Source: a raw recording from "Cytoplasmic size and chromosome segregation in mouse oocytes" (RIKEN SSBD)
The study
The authors artificially decrease or enlarge the cytoplasm of mouse oocytes, film controls alongside, and ask whether cytoplasmic size affects the acentrosomal spindle and chromosome segregation in meiosis I.

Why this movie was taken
It is one of many raw recordings collected to compare oocytes of different cytoplasmic size. Whether this oocyte is halved, doubled or a control was not recorded, nor was its stage at the first frame. It was not selected for what it shows and may be uneventful. Left panel: confocal fluorescence, a maximum projection of 11 planes 4 µm apart; green (EGFP) is probably spindle microtubules and magenta (mCherry) probably chromosomes, both inferred because the archive names no markers. Right panel: transmitted light, middle plane only. 199 frames, about 4.87 min apart, from 0 to 963.8 min; 20 are missing and black. 0.119 µm per pixel, field 53 µm, so part of the cell may lie outside it. Whole-field jumps are probably the microscope re-centring. Images are smoothed (gamma 0.8), with fixed contrast per channel, so a weak channel may show mostly background; bleaching is uncorrected. The projection hides depth.

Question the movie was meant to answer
How do the green and magenta signals change in shape, arrangement and position over time, and does the oocyte divide during the recording?

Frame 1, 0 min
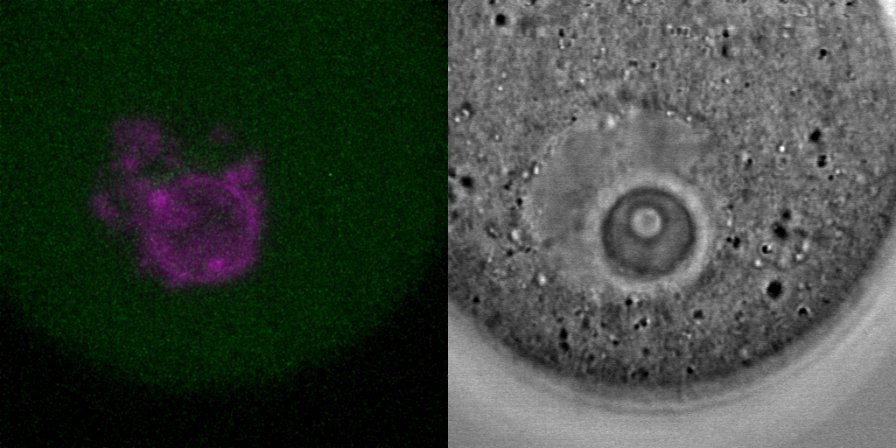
This is a mouse oocyte in prophase of meiosis I, its germinal vesicle (the large oocyte nucleus) intact: transmitted light shows a smooth, organelle-free nucleus within granular cytoplasm, holding one large, dense nucleolus with a pale vacuole-like spot. The chromosomes, as probably reported by mCherry, wrap the nucleolus as a ring with brighter clumps, which may be heterochromatin, while fainter strands reach into the surrounding nucleoplasm. This resembles the "surrounded nucleolus" arrangement, known from other work to mark fully grown, transcriptionally quiet oocytes competent to mature. The EGFP probe, probably binding microtubules, is diffuse through the cytoplasm, with no spindle or prominent aster. Whether the prophase arrest has already been released cannot be seen.

When arrest is released, CDK1 activation normally breaks down the nuclear envelope and condenses the bivalents. Lacking centrioles, the oocyte builds its spindle from many microtubule-organising centres and around chromatin, slowly makes it bipolar, aligns the bivalents, moves the spindle to the cortex by actin, and expels half of each bivalent in a small polar body.

The study asks whether cytoplasmic volume alters this spindle and the fidelity of segregation, perhaps by setting how much spindle material is available and how far nuclear factors are diluted. The cell extends beyond the field, but the visible edge of its cytoplasm curves like a sphere about 60 µm wide, smaller than the usual 70–80 µm mouse oocyte (PMC4728387), so this one may have had cytoplasm removed.

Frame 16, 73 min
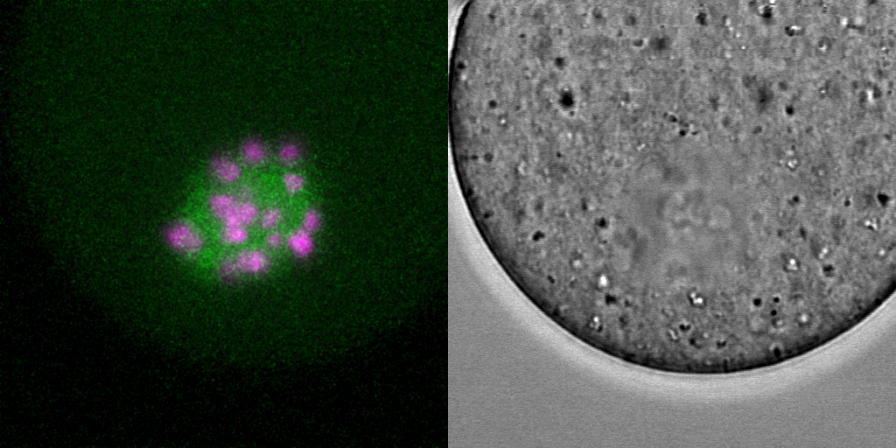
The oocyte has resumed meiosis and is now in early prometaphase I. The germinal vesicle was still present at 10 min, with chromatin thickening into strands around the nucleolus. By 15 min both nuclear outline and nucleolus were gone, though the chromatin still ringed the place the nucleolus had occupied; by 24 min the ring had collapsed and the chromosomes had gathered into a compact, brighter clump. That is expected if CDK1 activation drove envelope breakdown and condensation concentrated the label.

Microtubules follow rather than accompany breakdown: EGFP shows no clear enrichment at 15–24 min, appears between the chromosomes by 29 min, and brightens steeply around them through 39 min, which supports its reading as a spindle probe. Chromatin-generated RanGTP and microtubule-organising centres probably both promote this assembly. As the mass grows to 73 min, the clump loosens into separate bodies, probably bivalents, many now at the edge of the microtubule mass. In other mouse oocytes, growing microtubules and chromosome-bound motors push bivalents outward like this, individualising them before alignment. The mass remains roughly round, with no clear poles, and excludes granular organelles. It lies off-centre, with the chromosomes about 17 µm from the nearest cortex.

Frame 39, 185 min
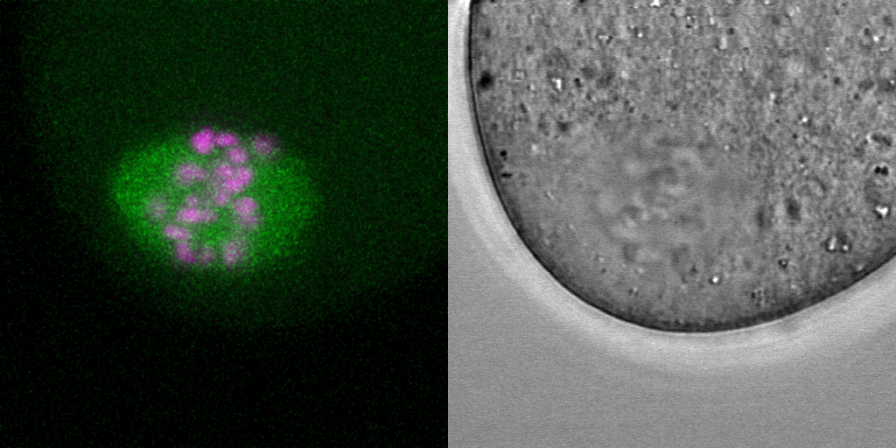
The spindle has become bipolar, and the bivalents are congressing toward its middle, so the oocyte is in mid-to-late prometaphase I. One end forms first: by 92–112 min the still roundish EGFP mass bulges on one side into a region holding few bivalents. It then lengthens into an ellipsoid, reaching about 27 µm by 136 min, and by 166 min both ends are largely chromosome-free. Kinesin-5 sliding of antiparallel microtubules and sorting of microtubule-organising centres toward the ends probably drive this, as in other mouse oocytes; the broad, centriole-free ends fit that. The spindle settles back to about 24 µm by 185 min, through true shortening or tilt.

Alignment lags behind elongation. Bivalents are scattered to 127 min and gather into a band across the long axis by 166 min. The band is broader at 185 min, with some bivalents off it, so attachments are probably still being corrected, although spindle tilt could widen it in projection. Homologues have not visibly separated.

The spindle as a whole has begun to shift outward: its chromosomes lie about 14 µm from the nearest cortex, against about 17 µm at 73 min. This may be slow actin-driven migration, side-on rather than pole-first, although cell rolling could add to it.

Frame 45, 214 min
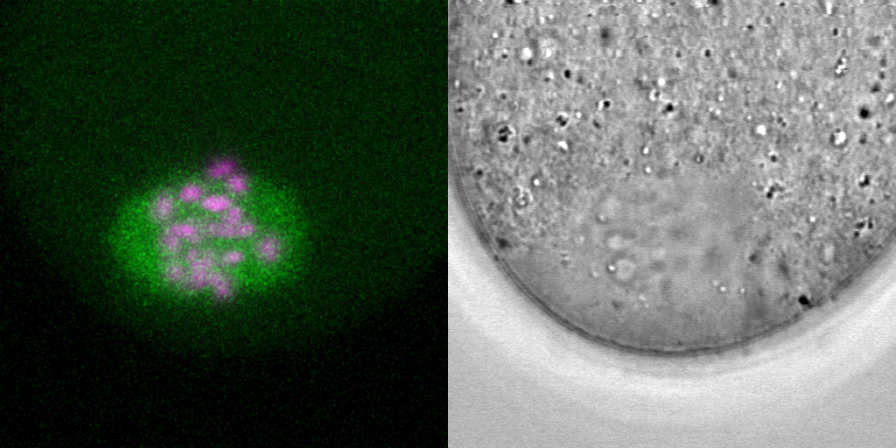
The oocyte stays in prometaphase I: the spindle holds its bipolar shape, at roughly 25 µm long, while the bivalents keep moving within it without forming a tight plate. Elongation has therefore paused while alignment continues. From 195 to 204 min several bivalents appear as short bars along the spindle's long axis, in both mCherry and transmitted light, and they tilt with the spindle when it tilts slightly. This suggests that homologous kinetochores are being pulled toward opposite poles while chiasmata and cohesin hold them together, although not every bivalent can be judged.

Others lie toward the poles at 204 and 214 min, and one or two protrude from the spindle's flank. In other mouse oocytes, bivalents oscillate like this for hours before stable kinetochore fibres form. The smaller number of bodies at 204 min is probably overlap or sampling depth, since more reappear at 214 min.

The cortical gap stays at about 6–8 µm, so migration is not evident and homologues have not separated.

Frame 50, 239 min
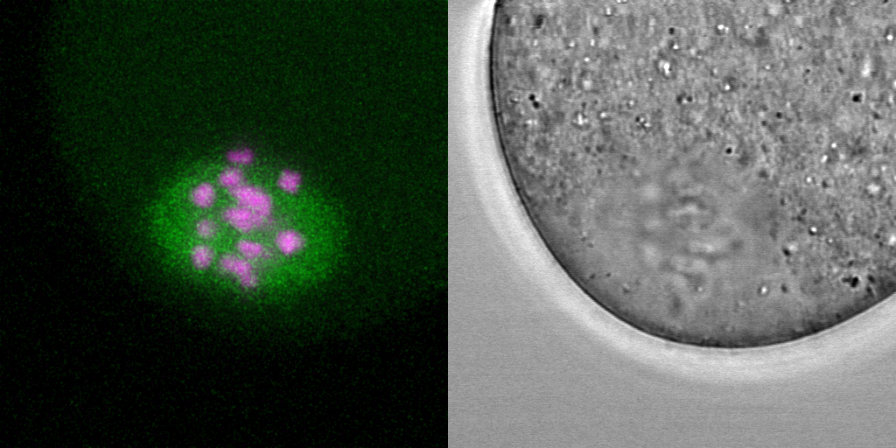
The oocyte remains in prometaphase I: its spindle is stable while the bivalents keep being repositioned. The EGFP-labelled spindle stays an ellipsoid about 24 µm long with broad ends. Elongated bivalents lie along its long axis at 219 and 224 min, and those seen in transmitted light tilt with the spindle as it turns slightly from about 229 min. That co-tilting supports bivalents being tethered to both spindle halves, with homologues still joined.

Congression is incomplete. By 239 min several mCherry bodies form a central cluster, but others sit off toward either pole, and one bivalent remains at the inner flank, outside the dense microtubules, throughout. It may be weakly or laterally attached, though projection cannot settle this. The two-sided scatter is not anaphase, because no two separating sets emerge. In other mouse oocytes, kinetochore fibres mature slowly over this period.

The gap to the nearest cortex stays at roughly 5–7 µm, so the tilt, which could partly be whole-cell rotation, is not evidence of migration.

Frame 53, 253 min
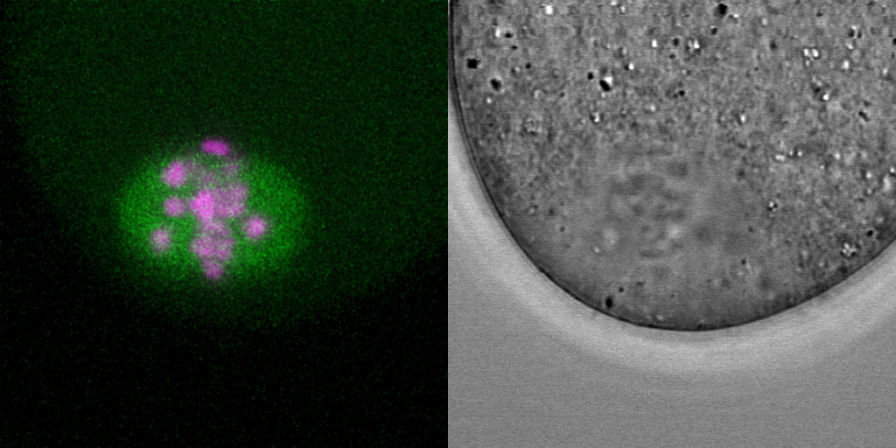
The oocyte is still in prometaphase I, and congression has advanced only partly. At 243 min the bivalents are spread as separate bodies across the middle of the spindle. By 253 min more of them lie in a column across its long axis, but about three remain toward one pole and one toward the other. Balancing forces from kinetochore fibres and chromosome-arm motors probably bring bivalents to the equator, while outliers may still be correcting their attachments. Some crowding could come from projection, as the spindle's long axis also swings back slightly.

The inner-flank bivalent persists: its mCherry signal dims at 243–248 min and returns at 253 min, more likely a change in depth than in the chromosome itself. It lies in line with the equatorial column, so it may be aligned along the axis but held at the spindle surface, perhaps laterally attached.

The EGFP-labelled spindle keeps its length and broad ends, so anaphase has not begun. Its cortical gap is now about 4–5 µm, with the chromosomes about 12–13 µm from the cortex, so any outward migration is continuing only slowly, with the spindle's side facing the cortex.

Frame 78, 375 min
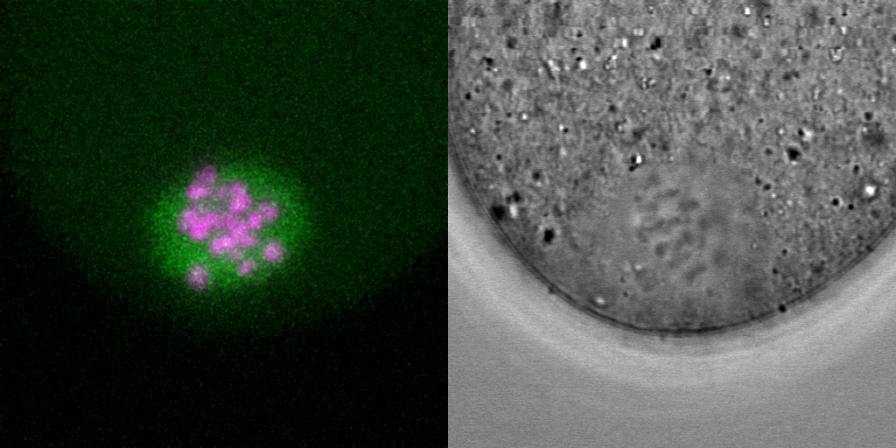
The oocyte has brought most of its bivalents to the spindle equator, reaching late prometaphase or near-metaphase I. By 273 min nearly all mCherry bodies form a column across the spindle, with about one outlier toward a pole, and the column persists at 292 min. Maturing kinetochore fibres probably stabilise this biorientation.

Between 292 and 302 min the bivalents spread into separate bodies, and by 312 min the EGFP-labelled spindle looks shortened from about 22 to 19 µm. The spindle has probably tipped in depth: foreshortening and an obliquely viewed plate would explain both changes, and many bivalents now look like dots rather than bars in transmitted light. Real loss of alignment or shortening cannot be excluded. From 336 to 375 min the spindle remains rounded and about 20 µm long, its bivalents cluster again, and one stays apart at the cortex-facing flank, perhaps unaligned. This is the opposite flank from the bivalent seen up to 253 min, so it may be a different one.

About six hours after envelope breakdown, no two separating sets have emerged. The cortical gap has narrowed to about 3–4 µm, with the chromosomes roughly 11–12 µm from the cortex, so the spindle appears to be creeping outward side-on, although rolling of the cell could contribute.

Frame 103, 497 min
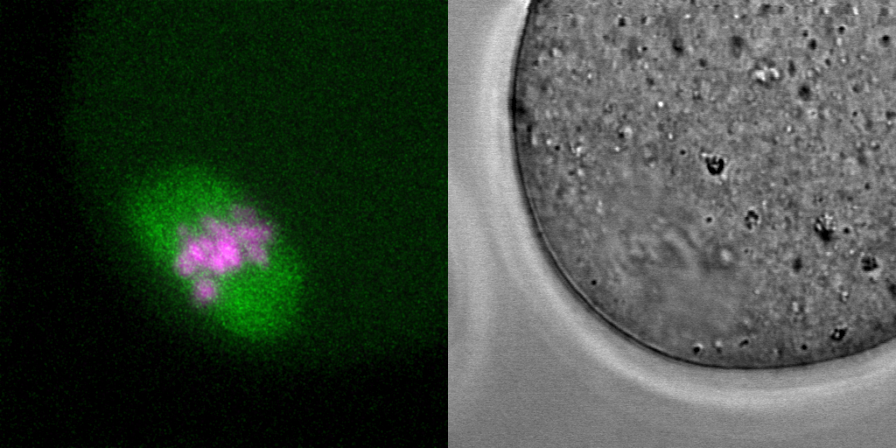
The oocyte has organised a well-aligned, bipolar metaphase I-like spindle without yet dividing. Bivalents form a loose column across the spindle at 394–409 min, then spread into a rosette of separate bodies as the spindle looks nearly round, shortest at about 16 µm at 428 min. The spindle lengthens again by 448 min, and by 463–467 min the bivalents occupy a compact band between two broad, chromosome-free halves. The band stays perpendicular to the long axis at 497 min. As it reappears together with a spindle about 24 µm long, the rounding was probably mostly tilt toward an end-on view, though some real elongation is possible. Stable kinetochore fibres pulling on still-joined homologues would hold this plate. One or two bivalents sit at the cortex-facing flank at 448–472 min and one remains there at 497 min, slightly off the plate and perhaps weakly attached.

The spindle lies roughly parallel to the nearest cortex, about 3 µm away, its chromosomes now some 7 µm closer to the surface than soon after envelope breakdown. Migration has therefore probably been slow and side-on rather than pole-first, unless the cell has also rolled.

The cytoplasm's edge curves like a sphere about 58 µm wide, roughly half the volume of a typical 75 µm mouse oocyte, so this is probably a reduced-cytoplasm cell, though its class was not recorded.

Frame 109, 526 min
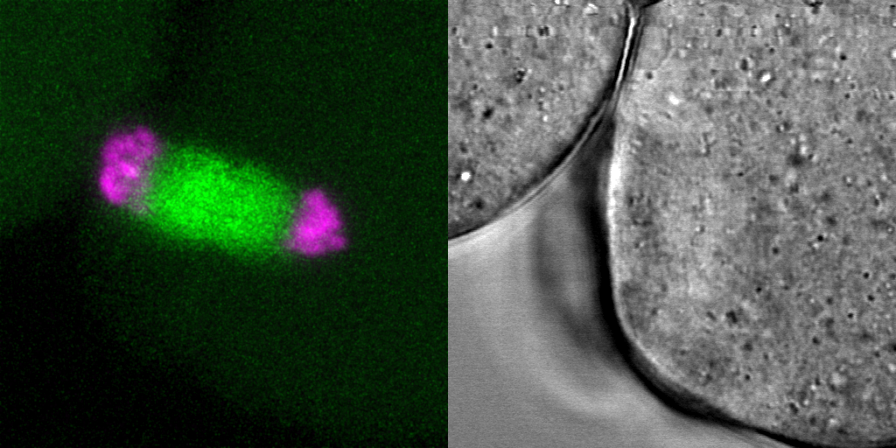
The oocyte has entered anaphase I, about 8.3 hours after envelope breakdown, and is beginning an outward bulge that may become a polar body. At 506 min the bivalents form a compact plate, with none apart at the flank. By 516 min the mCherry signal is in two sets about 20 µm apart, so the switch took under ten minutes. APC/C activation has probably let separase cleave arm cohesin, freeing homologues. No lagging chromosome is visible, although projection could hide one and does not prove equal segregation.

The spindle also turns. At 506 min it lies parallel to the cortex, but by 521–526 min its axis runs within about 15–35° of the cell radius, with one set pushed out beyond the main cell outline. In meiosis II, a protruding cortex and a one-sided furrow rotate the spindle this way (PMC3179692); something similar may act here, although cell rolling could account for part of the turn.

The sets reach about 25 µm apart at 521 min, probably through spindle elongation and poleward pulling. A thin EGFP-poor seam crosses mid-spindle, probably dense antiparallel overlap excluding the probe. By 526 min the microtubules are a narrower, brighter bundle between tighter chromosome masses.

Two lobes swell from the cortex at 516 min, and the outer set overlies one at 521 min. This fits the actin-driven spindle advance and protrusion known to follow anaphase onset (PMC6168559). The large body touching the oocyte at 526 min may be a neighbour, so cytokinesis is not yet established.

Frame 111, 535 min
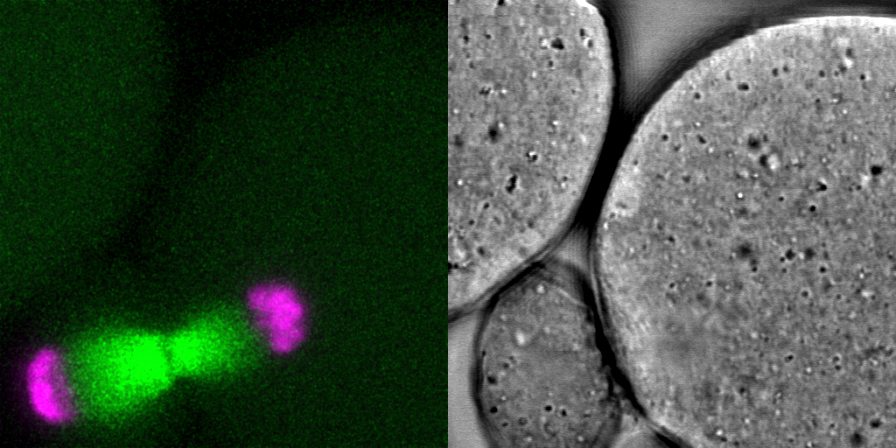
The oocyte is now dividing, in late anaphase to telophase I, and is pinching off its first polar body. The EGFP-labelled bundle is only slightly notched at 531 min, but by 535 min it has a tight waist crossed by a thin EGFP-poor seam, while the two chromosome sets have moved from about 24 to 28 µm apart. The waist lies at the boundary between the oocyte and a new granular body, with one set in each, so the furrow is probably an actomyosin ring compacting the overlapping midzone microtubules. The dim seam fits a forming midbody that excludes the probe.

At 531 min the cortex shows an elongated lobe and a smaller round bulge; by 535 min one body about 16 µm wide is evident, though whether the lobes merged is unclear. Each set is compact, with no visible chromosome left between them. EGFP still spans the waist closely, so abscission is not shown. The large cell alongside stays separate, supporting a neighbour rather than a division product.

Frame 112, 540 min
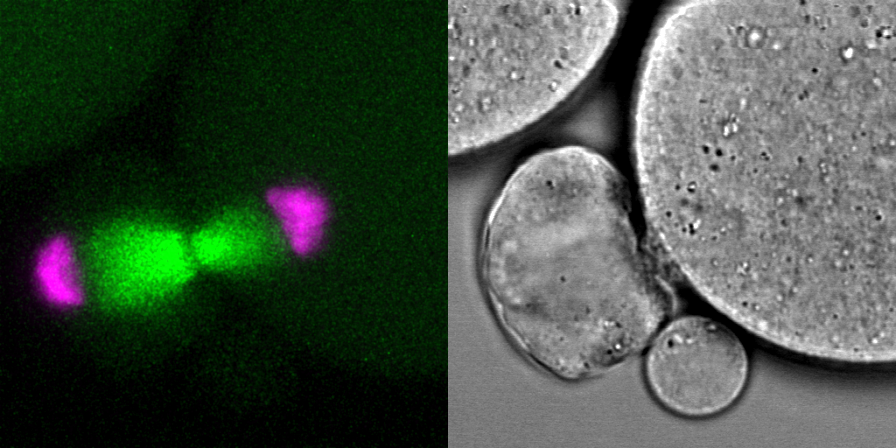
The oocyte is in telophase I and still constricting its polar body, but poleward movement has nearly stopped: the chromosome sets are about 29–30 µm apart, barely more than at 535 min. Each mCherry set stays compact, one inside the oocyte and one near the polar body's outer edge, with no visible laggard between. The EGFP-labelled midzone keeps its tight waist at the boundary between the two cells, slightly narrower if anything, and its seam persists. Microtubules still approach the seam from both sides, so the cytoplasmic bridge has probably not been cut.

With more of the polar body in view, it measures roughly 28 by 21 µm, indented where it meets the oocyte. Its width is a little under half the oocyte's diameter of about 58 µm, near the ratio of about 0.41–0.43 and below the 0.5 used to define large polar bodies in another study (PMC7341875), so the asymmetry of this division looks close to normal for a small cell. In that work the protrusion moulds itself around the outer half of the advancing spindle, which would tie polar body size to the spindle. No zona pellucida is visible around the pair, so the polar body is free to bulge outward. A separate 12 µm sphere, without visible spindle or chromosomes, may be the smaller bulge from 531 min, arguing against complete lobe merger, but its origin is not shown.

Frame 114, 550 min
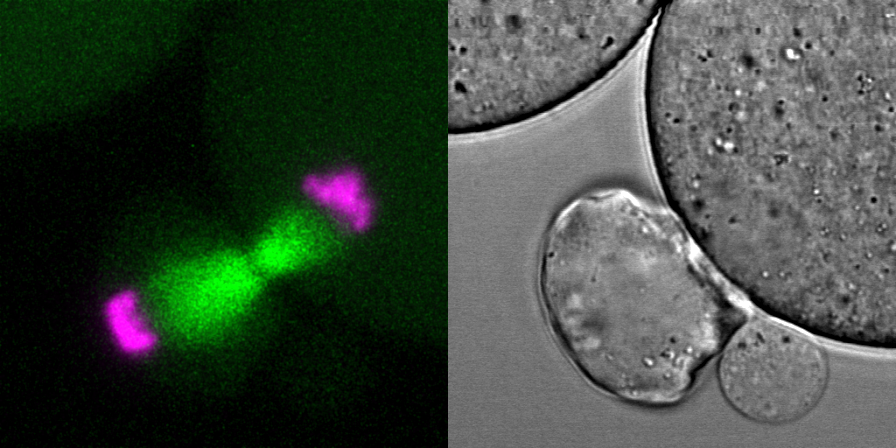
The oocyte stays in telophase I: chromosome separation has stopped, but the division has not visibly been completed. The two mCherry sets remain about 29 µm apart, so spindle elongation and poleward pulling are probably finished. Both sets stay compact, as expected for mouse oocytes, which usually enter meiosis II without rebuilding a nucleus.

The EGFP-labelled midzone keeps its tight waist, little if any narrower, and microtubules still approach the dim seam from both sides, consistent with an intact midbody bridge. On the polar body side the bundle becomes dimmer and more diffuse, perhaps because microtubules are starting to disassemble, although a change in depth could contribute.

The polar body and spindle axis swing together by nearly 20° relative to the field, so this is probably rotation of the dividing pair rather than spindle repositioning. The polar body's surface becomes more ruffled and notched near the oocyte, suggesting continued cortical contractility. The small sphere remains separate, without visible spindle or chromosomes.

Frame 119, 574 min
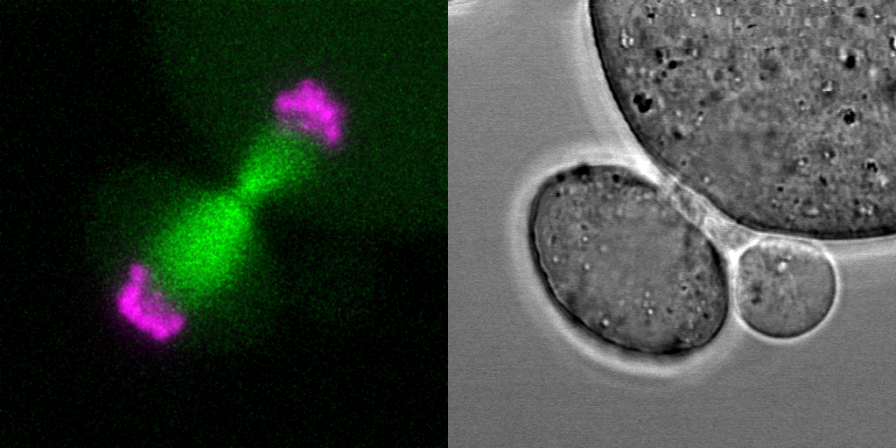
The oocyte stays in telophase I, relaxing its surface while slowly narrowing the link to the polar body. The polar body's ruffles fade by 560 min, leaving a smooth oval by 574 min, so cortical contractility has probably subsided everywhere but the cleavage site. The EGFP-labelled midzone thins there to its narrowest waist so far and its dim seam becomes less distinct, but microtubules still reach it from both sides, so abscission is not shown.

The chromosome sets remain about 29 µm apart but spread into broader crescents, with dimmer mCherry fringes facing the spindle from about 560–570 min. Trailing arms relaxing once poleward pulling ends could cause this, as could slight decondensation or tilt; neither set shows a nucleus. The polar body's microtubules persist as a broad mass, so its disassembly is not clearly advancing.

Spindle, polar body and small sphere turn together by almost 20°, supporting rotation of the whole pair.

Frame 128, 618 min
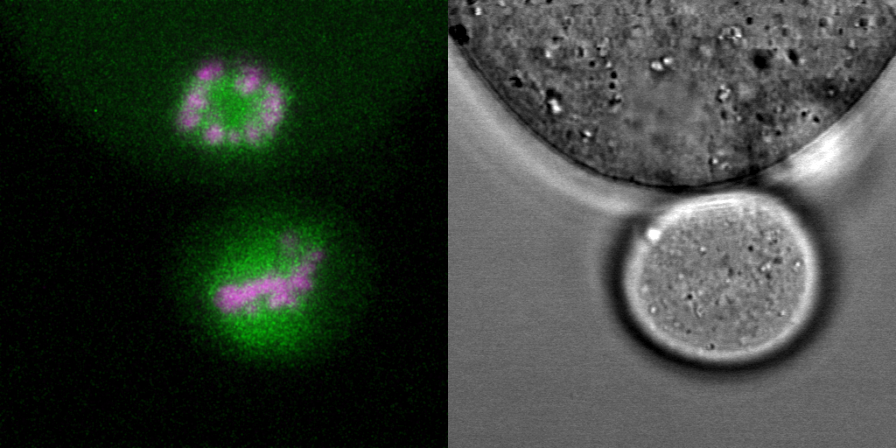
The oocyte has left telophase I and entered meiosis II, and the polar body is building a second spindle alongside it. The chromosome sets creep to about 32 µm apart at 584–589 min while the EGFP-labelled midzone thins to a thread by 594 min. The thread is barely visible at 599 min and gone by 604 min, so bridge microtubules have disassembled within ten minutes. The polar body loses its pointed neck and is round, about 23 µm across, by 608 min, suggesting abscission, though membrane sealing is not resolved.

Both sets go straight to new spindles with no nucleus visible, consistent with CDK1 activity rising again and chromatin promoting microtubule growth. As the bridge is lost the sets come closer, to about 22 µm by 618 min. In the polar body, EGFP appears on the outer side of the chromosomes at 599 min, and by 604–608 min they form a bar with microtubules on both sides. The old half-spindle has probably become one half, and new growth between the chromosomes and the surface has pushed the bar inward. In the oocyte, separate bodies, probably dyads, ring a round microtubule mass from 608 min, resembling early prometaphase I. Several polar body chromosomes splay from one end of their bar by 618 min, from incomplete alignment or tilt.

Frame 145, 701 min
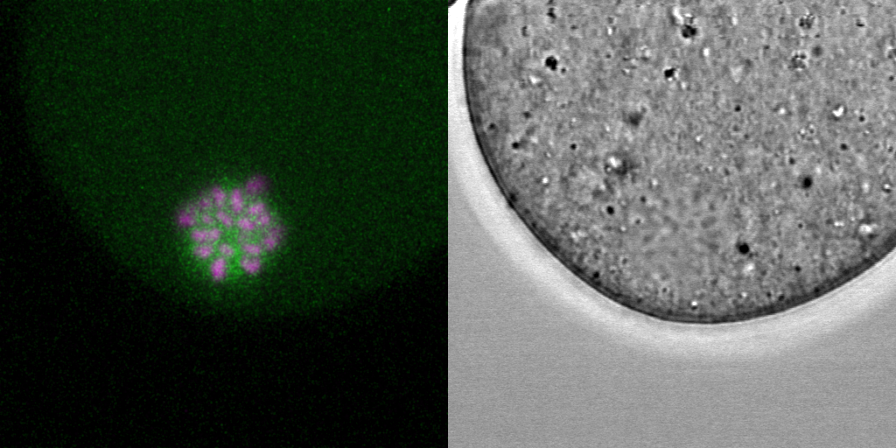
The oocyte is organising its meiosis II spindle, probably reaching late prometaphase or metaphase II. The hollow ring of chromosomes at 618 min fills in from about 628 min, becoming a disc of many separate bodies that stays about 12 µm wide through 701 min. Microtubules probably drew dyads inward as attachments formed, much as a prometaphase belt becomes a plate in mouse meiosis I.

The disc is probably a plate seen along the spindle axis: from 662 min many chromosomes are visible together in the single transmitted-light plane, and EGFP fills the gaps between them. Scattered, unaligned dyads could look similar in projection. Roughly 18–20 bodies fit the 20 dyads expected, but overlap prevents a test of euploidy. The spindle stays about 3 µm from the cortex, with no chromatid separation, compatible with the usual metaphase II arrest.

The polar body meanwhile loses its neat bar. Its chromosomes broaden at 623 min, lie scattered along an elongated EGFP mass at 628 min, and stay dispersed at 638–647 min, one body lying near the end of the mass at 638 min. Rotation may explain part of this, but scatter along an elongated spindle suggests that alignment was really lost. The polar body swings around the oocyte and has almost left the field by 652 min, so its fate is unknown.

